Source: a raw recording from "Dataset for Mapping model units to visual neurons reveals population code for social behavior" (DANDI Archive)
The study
The authors ask how the types of lobula columnar (LC) visual neurons together encode the sight of a female and guide a male fruit fly's courtship. They silence LC types in courting males, build a network model, and image calcium in five types (LC6, LC11, LC12, LC15, LC17).

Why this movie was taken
It is one of many recordings collected to measure LC responses to visual stimuli, and was not chosen for what it shows. A head-fixed Drosophila male (4-7 days old) on an air-supported ball faced a screen on its right with moving spots and an animated female changing size, position and rotation. Imaged is a right-hemisphere optic glomerulus, the massed axon terminals of one LC type (not named), expressing GCaMP6f (brighter with calcium). Single-plane two-photon. Left: fluorescence, fixed contrast. Right: smoothed rise above each pixel's 25th percentile in this clip. 200 frames, 0.3 s apart, 0-59.7 s of a longer session; each averages 15 raw frames. Sideways motion was corrected; movement in depth and bleaching were not. Speckle is photon noise. Stimulus times and scale are not recorded; the picture may be rotated or mirrored.

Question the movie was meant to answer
Does calcium in these axon terminals change during the visual session, and if so when, where and by how much?

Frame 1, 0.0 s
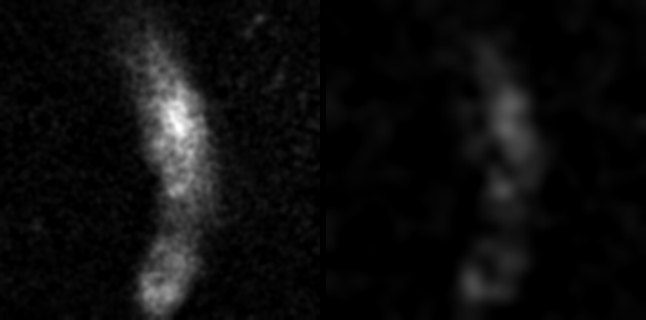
The glomerulus is a bundle of axon terminals from one lobula columnar type, whose dendrites each sample a small patch of the right eye's view in the lobula. From other work, each LC type pools tens of such cells, tuned to features such as small moving objects or looming, onto a single glomerulus, where much of the retinal map is lost and downstream neurons that steer courtship read the output. When the cells depolarize, voltage-gated channels should let calcium into the terminals, driving transmitter release and brightening GCaMP6f. The experiment asks whether spots or a simulated female recruit this population, and when.

At the start the terminals form a long, curved neuropil with a dense, bright upper body, a thin, dimmer waist and a lower lobe around a darker centre. This brightness alone cannot reveal activity, because it mixes resting calcium with sensor expression and packing of terminals. The rise map is the better guide: calcium sits only modestly above each pixel's low level, in the core of the upper body, a small spot near the waist and the rim of the lower lobe. The terminals are thus near rest or weakly active, perhaps ongoing drive or a fading earlier response, though bleaching could also make early frames look slightly raised.

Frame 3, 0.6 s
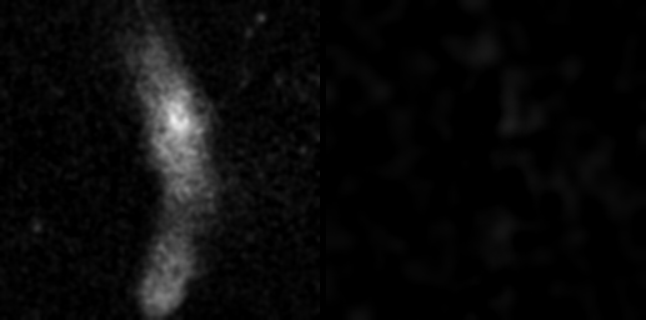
The terminals settle to their low calcium level within about 0.6 s, most simply read as the tail of a small response that began before the clip. The rise shrinks together in the upper body, near the waist and in the lower lobe: most is gone by 0.3 s, and by 0.6 s only patches no stronger than the surrounding noise remain. If so, calcium entry had already slowed or stopped, and pumps and buffers were clearing the terminals while GCaMP6f released its calcium, a decay that takes a few tenths of a second in other neurons. Loss along the whole glomerulus would suit a drive shared by many cells, but its trigger is unknown.

This is too fast for bleaching. A depth shift is possible, since the lower lobe's dark centre also fills in as its rim dims, but it is the weaker explanation: all parts fall from about 12-16% above their low level by a similar fraction, the glomerulus keeps its place, and bright points in the surrounding tissue hold their brightness. The bright upper core that persists probably reflects dense, sensor-rich terminals rather than ongoing activity.

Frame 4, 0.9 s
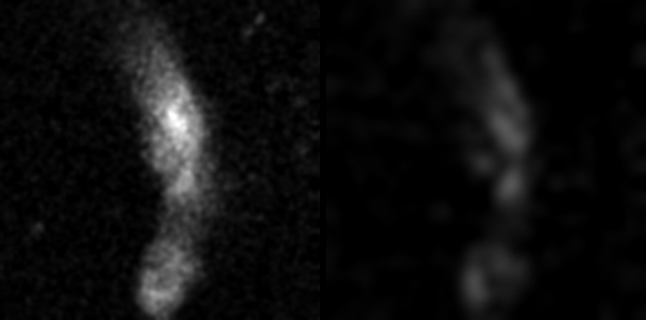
The glomerulus brightens within one 0.3 s step to much the state it had at the start, probably a second small calcium response shared along its length. The rise reappears as a streak along the core of the upper body, a small spot just above the waist and the rim of the lower lobe, whose dark centre opens again. In proportion the gain is even: about 13-20% above the low level in the tapering end, core, waist and lobe alike.

A brief volley of LC input reopening channels in terminals along the whole glomerulus would look like this, and GCaMP6f is fast enough to show it in one step. The lobe's switch between filled and ring-shaped leaves room for a slight depth shift, perhaps as the fly walks. But the glomerulus stays in place and bright points in nearby tissue neither dim nor brighten, so movement alone explains an even gain poorly. The ring may instead be where the lobe's active terminals lie.

The rise is modest and its trigger unknown, so it cannot be tied to a visual stimulus.

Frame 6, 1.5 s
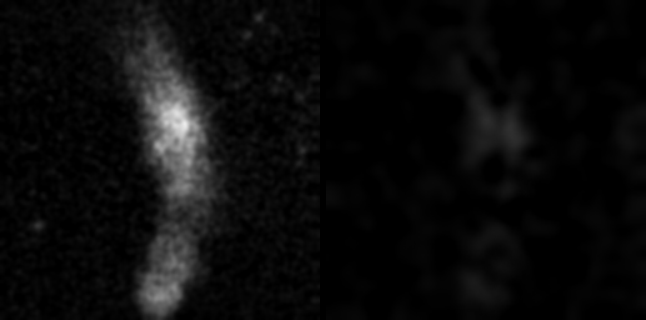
The terminals drop back toward their low calcium level by 1.5 s, ending an elevation that filled only two samples. At 1.2 s the rise is as large as at 0.9 s, averaging about 14% above the low level, but within the upper body it now lies along the convex flank, and it runs faintly through the waist into the lower lobe. One step later about 4% is left, mostly as a weak patch in the middle of the upper body.

The slide to one margin goes with a very small sideways slip of the upper body, so it need not mean that different terminals were active in turn. The total is steadier than its layout, and it then falls in every part at once. That fits a small volley shared by many LC cells, after which channels closed, pumps and buffers cleared a light load, and GCaMP6f unbound. A loss of about two thirds in 0.3 s is quick but possible for that sensor. A slight depth shift may add to the changes in the lower lobe, whose dark centre again fills in. No sustained visual response is evident.

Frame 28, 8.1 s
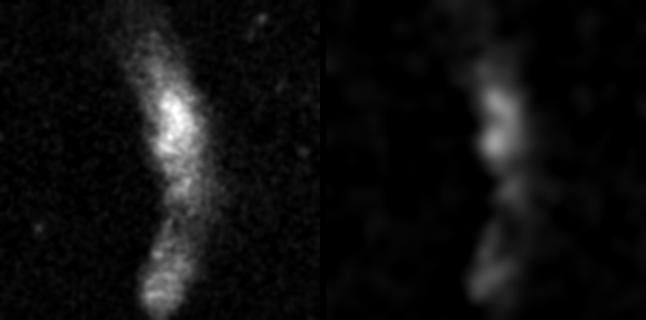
The terminals stay near their low calcium level for most of this interval, then show their strongest rise of the series by 8.1 s, the best candidate so far for a sizeable LC response. Weak patches in the upper body at 2.7-3.6 s almost vanish by 4.8 s. Around 5.7-6.3 s the tissue probably moves in depth: the tapering upper end gains about 20-27% while the lower lobe falls by up to 10%, and bright points beside the glomerulus dim to little more than half. Calcium entry would not dim those outside points, so the upper-body rise then is poor evidence of local firing.

By 8.1 s the pattern is different. The rise runs through two strong foci in the upper core, the waist and one side of the lower lobe, and every part gains a similar 17-24%. Such joint recruitment would fit many LC cells depolarizing together and calcium channels opening in their terminals, perhaps as a spot or the female moved, though stimulus timing is unknown. The outside points are back at their usual brightness, which favours calcium over a depth shift. Whether the rise lasts and decays as GCaMP6f should will help decide.

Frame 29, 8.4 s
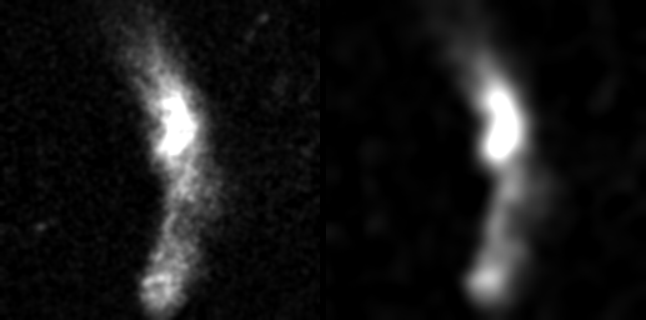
The terminals now show a clear calcium response, which builds on the rise at 8.1 s instead of flickering away. Within 0.3 s the two foci in the upper core merge into one block that saturates the display, so its true peak is hidden. A continuous band of raised calcium already runs through the waist to the lower lobe. In proportion the whole glomerulus is recruited: the waist stands about 60% above its low level, the lower lobe and core about 50% (for the core a lower limit), and the tapering upper end about 45%.

Calcium entry is probably still outpacing clearance, as LC cells keep firing and their terminals' channels keep opening; GCaMP6f's own rise time adds some lag. The core looks strongest mainly because its terminals or sensor are densest, so an equal fractional gain adds most light there; nothing shows it leading the other parts. With the retinal map largely lost, the hot spot need not mark one place in view.

Depth movement may still shape the lower lobe, but it poorly explains a gain of about half or more in every part at once. A spot or the female is a plausible trigger, though stimulus timing is unknown.

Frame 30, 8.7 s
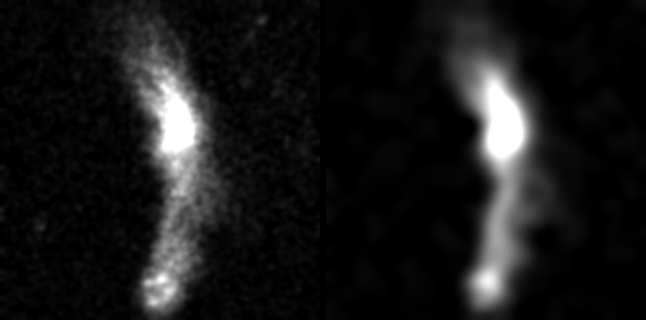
The LC terminals are still loading calcium 0.6 s after the response appeared, so the drive has probably outlasted a single brief volley. This is the highest sample yet in every part of the glomerulus. The saturated block in the upper core fills out and extends toward the tapering end. The raw fluorescence also clips across a larger, more solid part of the core, so its peak remains hidden. The band through the waist strengthens most in proportion, to about 80% above its low level, while the lower lobe and the tapering end reach about 60% and one focus near the lobe's tip intensifies.

Repeated firing would keep the terminals' calcium channels opening faster than pumps clear the load, and GCaMP6f would sum the successive entries. The band could be axons or terminals of the same active cells running along the glomerulus, or other cells joining in; a single plane cannot separate these.

The gain along the whole structure supports a real response. The lower lobe's sharper ring and the narrower band could be the pattern of active terminals or a slight shift in depth, so those local details are less certain.

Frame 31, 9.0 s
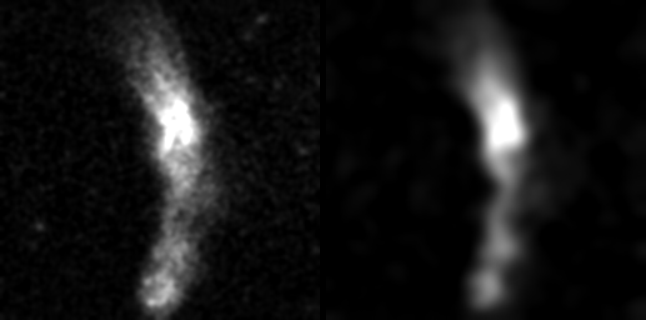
The LC terminals have passed their peak and begun to clear calcium everywhere, with the fastest loss in the waist and lower lobe. In 0.3 s the waist falls from about 80% to under 50% above its low level and its band becomes beaded, and the lower lobe falls from about 60% to under 40%. The upper core still saturates the rise map, but over only about a third of the earlier area, and its raw fluorescence is no longer one solid clipped block, so it is past its peak too. The tapering upper end dims least, from about 60% to 50%.

Firing has probably slowed, so pumps and buffers now outpace calcium entry while GCaMP6f unbinds. A partial, graded fall over one step fits that sensor and strengthens the case for a real response. The upper parts may outlast the rest because they loaded more calcium, clear it more slowly or are still driven.

The lower lobe's ring has softened again, so a depth shift may exaggerate the loss there. Whether the visual stimulus ended or moved on cannot be told.

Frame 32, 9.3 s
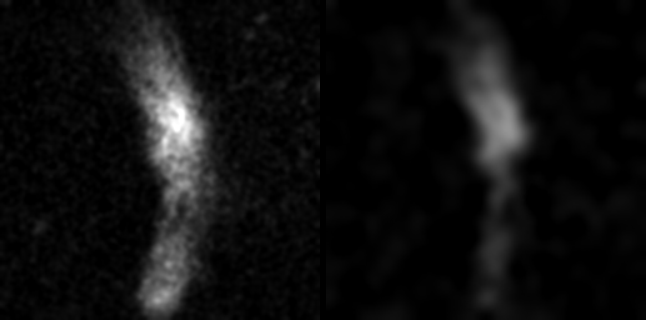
The LC terminals are now clearing calcium quickly throughout the glomerulus, and the upper parts lag behind the lower ones. In 0.3 s the core's rise drops from saturation to a moderate, even level, a further loss of about 40%, and the clipped block in its raw fluorescence shrinks to a small bright centre. The waist and lower lobe lose about 70% and fade to weak traces. The tapering end still holds about 60% of its peak and the core up to about half, against less than a fifth in the waist and lobe.

Strong drive has probably ended, with pumps and buffers removing calcium as GCaMP6f unbinds; losses this size fit the sensor's decay of a few tenths of a second in other neurons. The slower fall of the upper terminals could come from a larger load, slower clearance or a few cells still firing there. The more even upper body could mean that the most loaded terminals lost most.

The lower lobe's ring has filled in, so a depth shift may exaggerate its loss. Rise and graded decay over more than 1 s favour a real response, with its trigger unknown.

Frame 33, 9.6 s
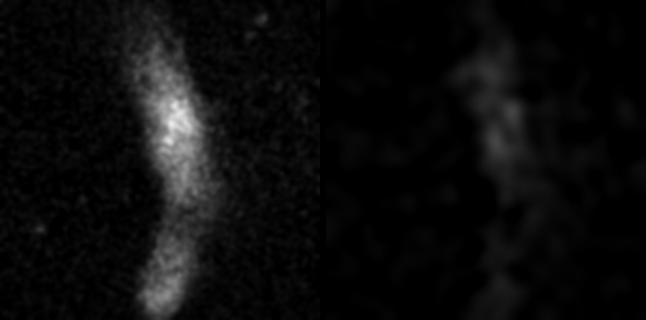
The LC terminals have cleared most of their calcium load, bringing the response close to its end about 1.5 s after it appeared. In the upper core the rise loses about two thirds of its remaining strength in 0.3 s, leaving two weak foci and a faint trace toward the tapering end, which is now the most raised part at about 14%. The waist and lower lobe halve again to about 5%, close to their low level.

A second large loss after the one at 9.3 s is what pumps, buffers and GCaMP6f unbinding would produce once channels had mostly closed, so firing has probably stopped or become sparse. The residual foci may mark terminals that loaded most or clear slowest, but they are now not far above noise.

The lower lobe stays filled in and in place across this step, so the core's fall is hard to blame on a depth shift. That supports a real, transient response, though it cannot show whether the stimulus left or the cells adapted.

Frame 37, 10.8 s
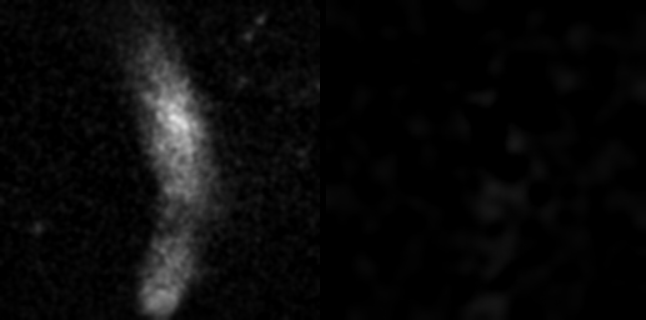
The LC terminals finish clearing their calcium and return to their low level, closing a response that lasted roughly 2 s from its appearance at 8.1 s. The last of the decay is quick: by 9.9 s only a small, weak focus remains in the upper core. At 10.2 and 10.5 s faint patches change place along the upper body from sample to sample, and by 10.8 s almost nothing stands above noise.

Pumps and buffers have probably restored resting calcium, with too little firing to reload the terminals. The shifting patches are too weak to count as new activity, and they weaken the earlier idea that the residual foci marked particular slow-clearing terminals.

The core stays brightest in raw fluorescence even with its rise gone, which supports dense, sensor-rich terminals there. Full recovery shows a transient event rather than a lasting shift in depth, but not whether the stimulus ended or the cells adapted.

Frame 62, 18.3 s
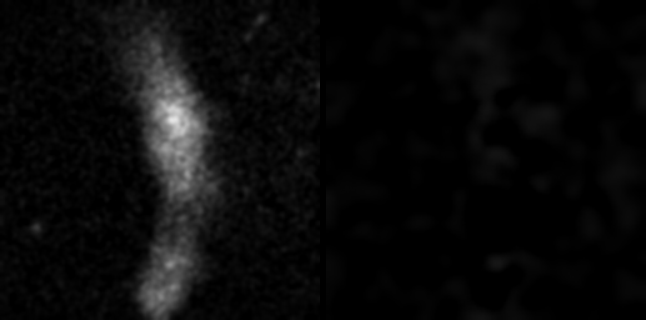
The LC terminals stay near resting calcium for these 7.5 s, so the population is not visibly recruited again after its one strong response. In the samples about 1.2 s apart, only weak patches appear along the glomerulus. The clearest are in the upper body at 12.0 s and a faint arc around an unraised centre at 15.9 s, and neither persists in place to the next sample. They could be sparse firing in a few terminals, slight movement or photon noise, and are too weak to separate.

A repeat of the roughly 2 s response would probably have been caught, though a shorter volley could fall between samples. The quiet suggests that the cells received little effective drive, because no suitable stimulus was present, or because they had adapted or were inhibited. Without stimulus times these cannot be told apart. The upper core stays brightest throughout, again fitting dense, sensor-rich terminals rather than ongoing activity.

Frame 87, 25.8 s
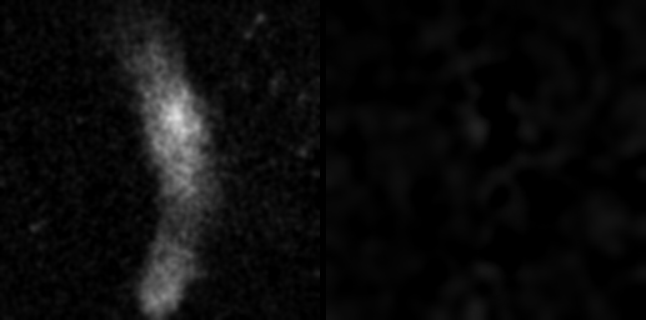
The LC terminals remain near resting calcium for another 7.5 s, extending the quiet after the single strong response to about 15 s. The nearest thing to recruitment is at 22.2 s, when a faint rise follows the glomerulus from the upper core through the waist into the lower lobe. Lying along the terminals rather than scattered across the background, it could be a weak volley shared by many cells. It is far below the 8.4 s response, however, and by 23.4 s only fainter, rearranged patches remain, so slight movement or noise explains it as well. By 25.8 s the patches within the glomerulus are no stronger than those outside it.

The cells are therefore probably receiving little effective drive. Adaptation left over from one 2 s response seems a less likely sole cause as the silence lengthens, but an absent or unsuitable stimulus and inhibition both remain possible.

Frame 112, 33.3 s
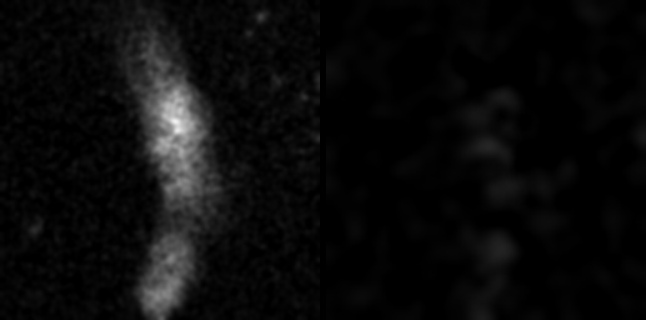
The LC terminals stay near resting calcium for another 7.5 s, so at this sampling no second strong response has appeared in about 22 s. Faint rises along the glomerulus come and go. At 27.0 s one lies low in the upper body with a thin streak along one edge of the lower lobe, and at 30.9 s a dim band runs from the lower part of the upper body through the waist into the lobe. Each is much reduced or rearranged by the next sample, and the patches at 33.3 s are no stronger.

Sparse firing in a few cells could load terminals this weakly, but a streak hugging an edge is what slight tissue movement leaves. Photon noise is also larger where terminals are brighter, so lying along the glomerulus is weaker evidence for a shared volley than I suggested at 22.2 s. Effective drive to the population is probably still low, whether for lack of a suitable stimulus or through inhibition.

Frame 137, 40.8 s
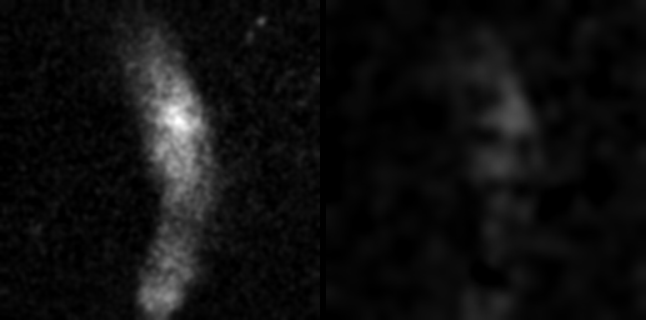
The LC terminals rest near their low calcium level for most of this interval, then show at 40.8 s their clearest rise since the strong response ended. A weaker rise along the upper body and lower lobe at 37.2 s is mostly gone by 38.4 s, and only faint patches return at 39.6 s. By 40.8 s two moderate foci stand out, one on the convex flank of the upper core and one just below it, with a fainter trail through the waist.

A moderate volley in part of the LC population could be opening calcium channels in these terminals, and two upper foci also marked the onset at 8.1 s. This rise is far weaker than at 8.4 s, however, and the waist now looks broader and more continuous, so tissue movement could create the flank focus. Whether the foci merge and grow, as they did before, or vanish at once should separate renewed drive from movement.

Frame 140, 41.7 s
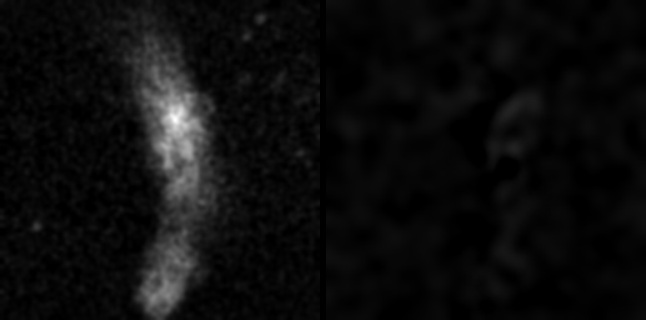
The LC terminals do not build on the rise at 40.8 s, and they fall back close to resting calcium by 41.7 s. Its two foci never merge or grow, unlike those at 8.1 s. By 41.1 s the lower one and the trail through the waist have mostly gone, leaving a weaker, compact focus on the convex flank. At 41.4 s the remaining rise is a faint arc in the core, and at 41.7 s only a thin, partial outline.

Averaged over the terminals, the rise halves in the first 0.3 s, from about 10% to 5%, and then fades, in the upper body, waist and lobe together. A small volley that ended at or before 40.8 s would leave such a decline as pumps cleared calcium and GCaMP6f unbound. The shifting residue is close to the noise, so its changing shape says little either way. The glomerulus stays nearly in place and bright points beside it keep their brightness, which argues against a large depth shift, though slight tissue movement may shape the flank focus. The 40.8 s rise is therefore a plausible small response, with no sustained renewed drive to the population.

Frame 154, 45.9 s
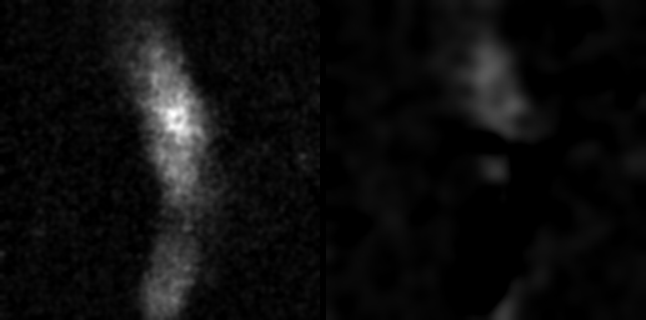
The glomerulus probably moves at 45.9 s, so the apparent rise there is not good evidence that LC terminals were recruited. The upper half of the upper body looks raised up to an abrupt edge. Beyond that edge, apart from one small patch, the lower upper body, waist and lobe fall below their usual low level. The lower lobe is also dimmer and displaced away from the core, and its rounded tip is no longer in view. Calcium entry and clearance would change brightness in place, not shift the lobe, so the tissue has probably slid or tilted in depth, perhaps as the fly moved its body.

Before this, the terminals stay near resting calcium, except for a weak to moderate rise at 44.4 s along the upper body and lower lobe together. The anatomy keeps its place then, so a small shared volley is possible. It is gone by 45.3 s, as GCaMP6f clearance allows, but is far weaker than the 8.4 s response.

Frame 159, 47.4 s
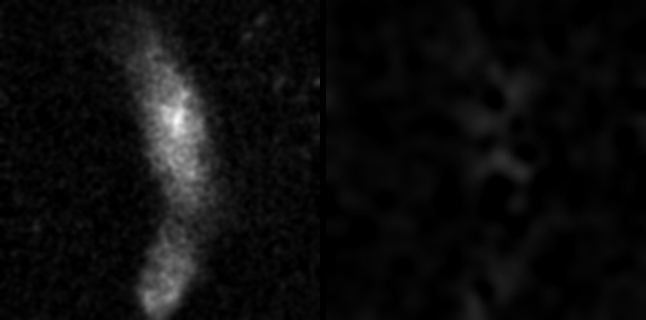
The glomerulus slides back to its usual place over about 1.5 s, and the apparent rise disappears with it, which strengthens the reading of 45.9 s as movement rather than LC recruitment. The lower lobe's rounded tip returns to view and its terminals regain brightness, while the zone below resting level shrinks from the waist and lobe until only small pits remain at 47.4 s. Raised and lowered regions fade together, as expected when the same terminals come back into the plane; calcium clearance would not refill the lobe.

The recovery is not perfectly smooth. The upper-body rise sharpens into foci at 46.2 s and drops at 46.5 s, while the lobe is still well below its usual level, so a small, brief calcium entry could be superimposed. Uneven tissue motion explains it as well, probably from the fly's posture or walking. At 47.4 s the terminals are again near resting calcium, with no sustained drive evident.

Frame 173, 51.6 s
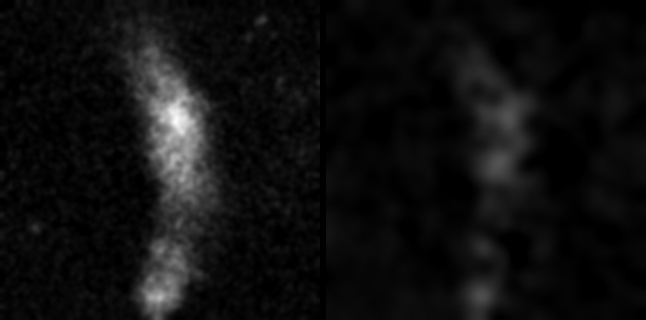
The LC terminals stay near or slightly below resting calcium until about 51.0 s, then show a moderate rise along the whole glomerulus at 51.6 s, a fresh candidate for shared recruitment. Before it, a compact focus in the upper core at 48.0 s is mostly gone by 48.9 s. From 49.2 to 50.1 s the tapering end dips by about 10% and the core by about 5%, while the dark background dims evenly across the field and snaps back at 50.4 s. That could be screen light leaking into the detector and falling as a dark stimulus grew. If so, the terminals as a population did not answer it, although the waist alone rises slightly, perhaps through movement.

At 51.6 s two foci in the upper body join through a fainter band that reaches the tapering end, and a separate focus appears near the tip of the lower lobe. In proportion all parts gain a similar 12-16%, including the dim waist. A volley in many LC cells could open calcium channels across the terminals like this, and the layout resembles the onset at 8.1 s, though weaker. The glomerulus keeps its place, unlike at 45.9 s, so calcium is the likelier reading, though the lobe's uneven texture leaves room for a slight depth shift. Growth over the next samples would favour sustained drive.

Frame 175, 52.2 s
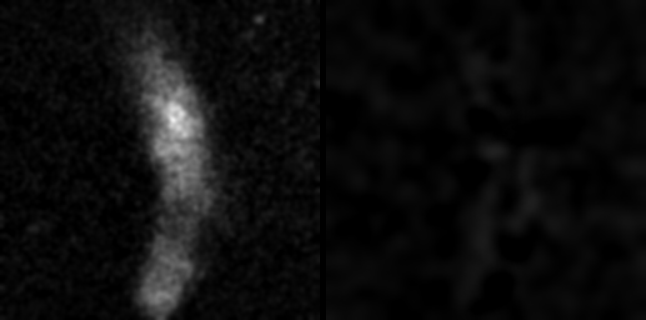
The LC terminals do not build on the rise at 51.6 s and are back near resting calcium by 52.2 s. Most of it is lost in the first 0.3 s: the lower of the two upper-body foci and the one near the lobe's tip almost vanish by 51.9 s, leaving a weak trace in the upper core. By 52.2 s that has also gone, and only faint patches no stronger than noise remain.

A single small volley would end this way, with calcium channels closing and pumps clearing a light load as GCaMP6f unbinds. The mean rise falls by about two thirds in one step, quick but possible for that sensor after so small a load. The strong response at 8.1 s instead grew for two more samples and took over a second to decay, so sustained drive is absent here. The waist looks fuller and the lobe more even as the rise goes, so a slight depth shift may contribute. It explains the event less well than calcium, because every part had gained a similar fraction, the glomerulus did not move, and bright points beside it changed little. The rise is therefore a probable small, shared response with an unknown trigger.

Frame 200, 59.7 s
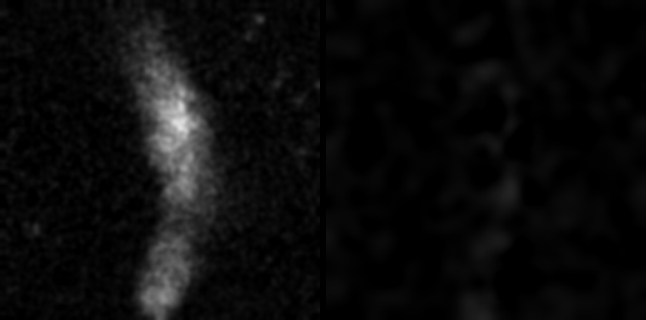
The LC terminals stay near resting calcium for the final 7.5 s, with no sign of renewed recruitment. The strongest traces are a faint patch from the lower upper body into the waist at 55.8 s and a weak spot in the lower lobe at 57.3 s. Neither persists in place, and both are close to the noise, so sparse firing, slight movement and photon noise cannot be separated.

The clip therefore offers one strong response, from 8.1 s to about 10 s. In absolute light it was largest in the dense upper core, where its peak is hidden by saturation. In proportion the whole glomerulus took part, by about half to four fifths above its low level, and the upper parts cleared more slowly than the waist and lobe. Many LC cells probably fired together briefly, then pumps and buffers cleared their terminals. Much smaller shared rises at the start and near 40.8 and 51.6 s were probably brief volleys. The long stretch without another strong response would suit cells that need a particular stimulus, but adaptation or inhibition could contribute, and without stimulus times the trigger remains unknown.

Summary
Lobula columnar cells carry visual features from the lobula to this glomerulus, where firing should open calcium channels in their terminals, driving transmitter release and brightening GCaMP6f. Early rises of about 14% (0 and 0.9-1.2 s) were shared evenly along the glomerulus and were probably small responses. The terminals then gave one strong response. Calcium rose everywhere at 8.1 s, saturated the upper core at 8.4 s and peaked in all visible parts at 8.7 s. All parts were falling by 9.0 s, the waist and lower lobe fastest; little remained by 9.9 s, and the terminals were near rest at 10.8 s. Many cells probably fired together for about a second, before pumps and buffers restored resting calcium. Weaker shared rises of about 8-13% at 40.8, 44.4 and 51.6 s did not grow into sustained responses. At 45.9 s the lower lobe shifted and dimmed while the upper end brightened and points outside the glomerulus faded, then all recovered by about 47.4 s, which indicates tissue movement; a smaller movement occurred near 6 s. The terminals ended near rest at 59.7 s.

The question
The movie answers this partly. Calcium in the terminals very probably did change, once strongly: the rise appears at 8.1 s, peaks at 8.7 s, decays from 9.0 to 9.9 s and is gone at 10.8 s. It involved the whole imaged glomerulus. At the peak the waist stood about 80% above its low level, the lower lobe and tapering upper end about 60%, the lower upper body about 50% and the core at least 58%, a lower limit because it saturates the display. The core looks strongest in absolute light because it is brightest at rest; a slight depth shift may also distort the lobe. Small shared rises at 0, 0.9-1.2 and 51.6 s are probably calcium, and those at 40.8 and 44.4 s possibly so. Without stimulus times, the movie cannot show whether a spot or the female caused any response.

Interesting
1. The whole glomerulus responded by a similar fraction, but the core and tapering end kept up to about half or more of their peak at 9.3 s, when the waist and lobe kept less than a fifth. The upper terminals may clear calcium more slowly or belong to cells driven for longer; in the LC6 glomerulus some spatial order survives (PMC7744102). The difference is clear, its cause uncertain, and a small depth shift may exaggerate it. Volumetric imaging with a calcium-insensitive red marker, while spots visit different positions, would test this.

2. One response of about 2 s was followed by nearly 50 s without a comparable one. At 49.2-50.1 s the background dimmed evenly across the field, as if screen light leaking into the detector fell, and the terminals as a population did not rise. In four other recordings of this dataset similar dimming accompanied calcium rises. These cells may prefer another stimulus, or may be adapted, inhibited or suppressed by behaviour; walking weakens small-object responses of LC11, LC12 and LC15 but not LC6 or LC17 (PMC9651947). The lack of another strong response is certain within this plane; the stimulus and the reason are guesses. Repeating identical stimuli with logged times and ball tracking would separate these.

3. The glomerulus moved at 45.9 s and recovered over 1.5 s. Raised calcium should brighten its parts together, whereas this movement brightened one end and dimmed the other, a contrast that helps to tell the two apart. Walking or a postural change could pull on the brain. Movement is very likely, its source unknown. Ball and body video alongside a red structural channel would test this.

